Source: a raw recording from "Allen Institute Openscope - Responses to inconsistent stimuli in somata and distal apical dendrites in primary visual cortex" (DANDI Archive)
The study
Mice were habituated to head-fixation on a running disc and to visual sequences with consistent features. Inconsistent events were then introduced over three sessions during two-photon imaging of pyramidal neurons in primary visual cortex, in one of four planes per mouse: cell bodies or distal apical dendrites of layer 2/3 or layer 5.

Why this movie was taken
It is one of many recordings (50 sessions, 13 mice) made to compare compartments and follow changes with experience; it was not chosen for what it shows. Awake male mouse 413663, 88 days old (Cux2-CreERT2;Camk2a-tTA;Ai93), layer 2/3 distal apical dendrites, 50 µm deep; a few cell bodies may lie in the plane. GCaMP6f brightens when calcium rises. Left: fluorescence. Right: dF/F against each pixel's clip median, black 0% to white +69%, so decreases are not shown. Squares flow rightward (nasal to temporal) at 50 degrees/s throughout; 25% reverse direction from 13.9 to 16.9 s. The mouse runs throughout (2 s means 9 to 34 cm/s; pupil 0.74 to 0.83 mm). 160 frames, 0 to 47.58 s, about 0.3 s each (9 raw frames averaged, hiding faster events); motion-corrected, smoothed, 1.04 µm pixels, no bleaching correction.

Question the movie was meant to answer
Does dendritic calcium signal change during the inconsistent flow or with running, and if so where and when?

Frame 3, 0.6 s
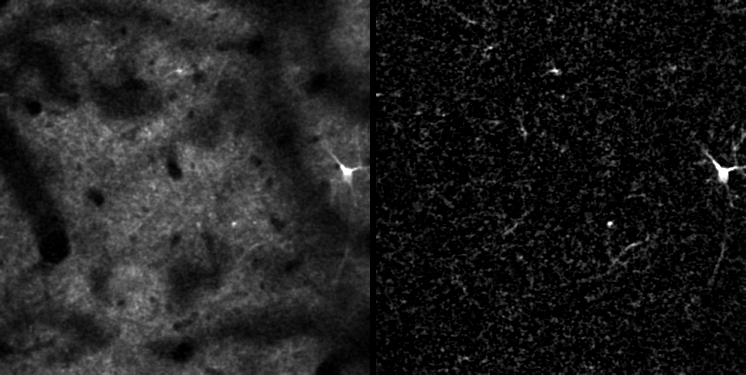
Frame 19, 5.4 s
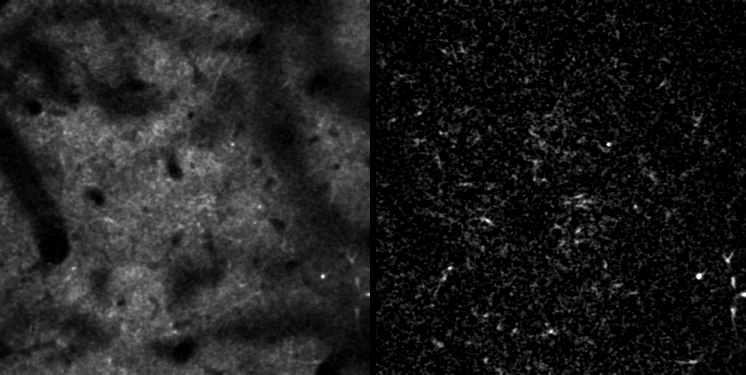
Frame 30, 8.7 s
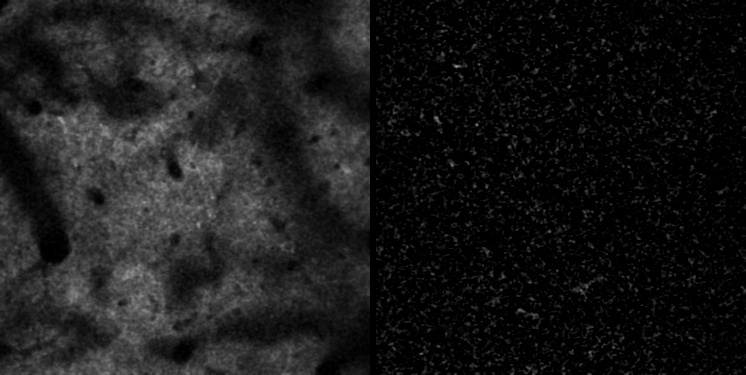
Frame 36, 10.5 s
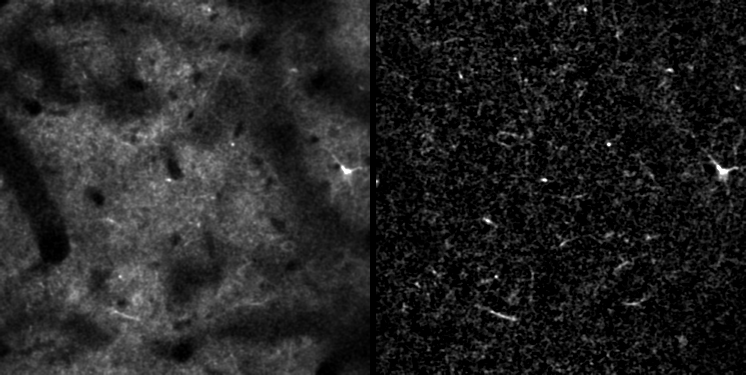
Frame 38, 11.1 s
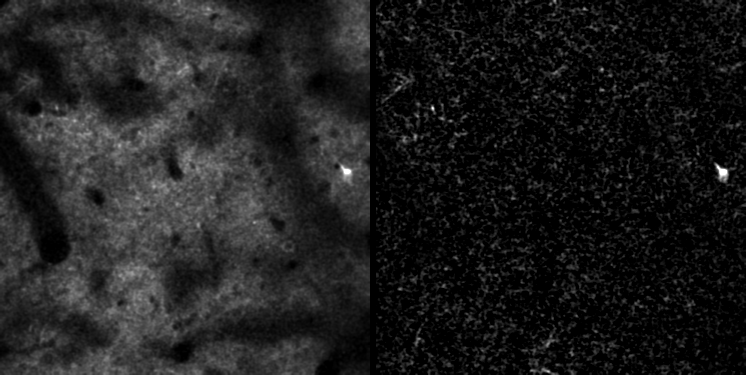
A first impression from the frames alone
The edge neuron's distal branch joins some strong events and not others. Seen: the thin process further along the edge is visible with strong core signal at 0.6, 10.8, 37.1, 43.4 and more faintly 44.6 s, and also with a weaker core at 38.0 and 43.1 s. At 27.5 s the core saturates as strongly as in any event and the proximal branches are lit, yet this process is not visible. That event also rose unusually slowly, over about 0.6 s. Known from other work: back-propagating spikes invade distal dendrites to a variable degree, depending on burst frequency, inhibition and local input. Inference: branch invasion may be gated from event to event, so core and tuft calcium are not interchangeable in this cell. The main alternative is a small axial shift that takes the thin process out of focus at 27.5 s.

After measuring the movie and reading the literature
Far process follows one neuron's bursts unevenly
A thin process about 100 micrometres from a bright neuron brightened in all 10 of that neuron's strongest events, so it does not skip any, but by very different amounts, and this movie cannot tell signalling in the branch from small focus changes or another cell's overlapping branch.

The tests that would decide this could not be run: tracing the process in a z-stack, per-frame axial position, and full-rate data across the session. What follows is one process beside one neuron, in 14 core events of one clip, plus two larger events in the same mouse's next session.

Layer 2/3 pyramidal neurons send branches to the surface, and how closely calcium there follows the cell's output is a long-standing question. The first reader proposed that a far process joins some strong events and skips 27.5 s. It does not skip. The process exceeds every quiet frame in 10 of the 10 strongest events and 11 of 14 overall; the three undetected have weaker cores. At 27.5 s it is weak but above the quiet 99th percentile, the core is less saturated than in the 0.6-14 s events, and 7.2 and 14.1 s have similar ratios. Coupling to the core is strong, r = 0.76 against a shift maximum of 0.22.

What remains is graded variation. A fixed ratio is rejected (chi2 155, 13 df), though much of the excess comes from three events, two of them including weak-core frames; without them it is 47.6 for 10 df, and among the eight events before 30 s only 18.4 for 7 df. In those eight, the ratio rises with core amplitude, and the process fades faster than the core, so weak or slow events should look dim: an ordinary account of 27.5 s. The ratio is higher after 30 s (8 against 6 events, p = 0.001, post hoc), while proximal branches show no trend.

Evidence against a single-cell reading: the process is strong with weak cores at 34.4 and 43.1 s, an adjoining fork varies differently, and one proximal branch was also low at 27.5 s. A visible neighbour, running and pupil do not explain the ratio. Motion checks show no step but have unproven depth sensitivity. Averaging nine frames could hide brief motion. In session 2 the process appears in 1 of 2 larger core events.

The source papers do not report this in the passages read; the companion states somata and dendrites were not recorded in the same cells. Loss of weaker somatic events in tufts is known in V1 layer 5, branch differences in layer 2/3 slices, and partly independent dendritic events in vivo with an axial-motion warning. Only the post hoc shift after 30 s is left as new, and it is weak. Cause and ownership are inferred.

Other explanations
(a) Axial shift or tilt across a thin oblique dendrite (about 25%). For: ratio steps up after 30 s while thick proximal branches show no trend (p 0.30, 0.76, 0.71); different segments light in different events; the adjoining fork is bright when the process is weak (frames 41, 47: fork z 5.4, 6.1; process 3.0, 2.3) and the reverse at frame 109 (2.0; 9.5). Against: lateral residual at most 0.15 px; static-image correlation at frame 93 ordinary, 59th percentile; no step in quiet-frame structure. No positive control for 1-3 um depth sensitivity, so not excluded.
(b) Another cell's process overlapping or owning it (about 20%). For: weak-core events; fork junction. Against: core coupling in both sessions. The one visible candidate, near (305,165), was tested: adding it raises R2 only from 0.563 to 0.566 (shift-null 95% 0.573), and it is silent at 32.3 s (z 0.6) when the process is strongest. An unseen cell is not excluded.
(c) Noise or saturation alone (under 5%): unsaturated pixels keep the spread.
(d) Running or pupil: ratio against 2 s speed rho 0.19, p 0.51; pupil rho -0.01, p 0.97 (14 events, low power). Inconsistent flow: only 14.1 and 15.0 s fall in it, too few to test.

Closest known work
Nearest opened: PMC6974354 (passages). V1 layer 5, awake: almost all tuft events appear in the soma, at least 40% of somatic events attenuate by amplitude and distance, branch-specific events under 3%, coupling unaffected by locomotion or vision. Same: the far signal is lost mainly in weaker core events. Differs: layer 5, identified branches, many cells.
PMC6821494 (opened, passages): layer 2/3 motor cortex, soma with contiguous dendrite; most dendritic events are coincident with global ones, some independent; warns that small axial motion confuses thin dendrites and groups frames by z, the control missing here.
PMC8979587 (opened, passages): layer 2/3 slices; back-propagating spikes fail to evoke calcium in some branches, not in sister branches. Differs: fixed branch identity, in vitro.
PMC13050696 (opened, passages): review of variable back-propagation, mainly L5 and CA1.
PMC10860604 (opened, passages): same project, no same-cell data.
PMC6740370 (Waters et al. 2003, layer 2/3 tuft): could not be opened.
Left as new: only the post hoc rise in ratio after 30 s, in one cell with unproven ownership.

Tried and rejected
Lateral motion: residual at most 0.15 px. Saturation: unsaturated pixels keep the variation. Peak-only kinetics: event sums still vary. Core amplitude alone: over all 14 events rho with ratio -0.03. Running, pupil and the visible second cell: no explanatory power. Axial proxies: uninformative; the late-early split-half r of 0.22-0.30 appears at any cut. The first 'up' region was misplaced and corrected. Projection or excerpting: the movie is a single plane, not a depth projection, but 9 raw frames are averaged and smoothed, so sub-0.3 s motion or spike timing is hidden and could change a thin process's amplitude; the 47.6 s excerpt sets the median baseline and holds one transition only. None of these can be checked without raw data.

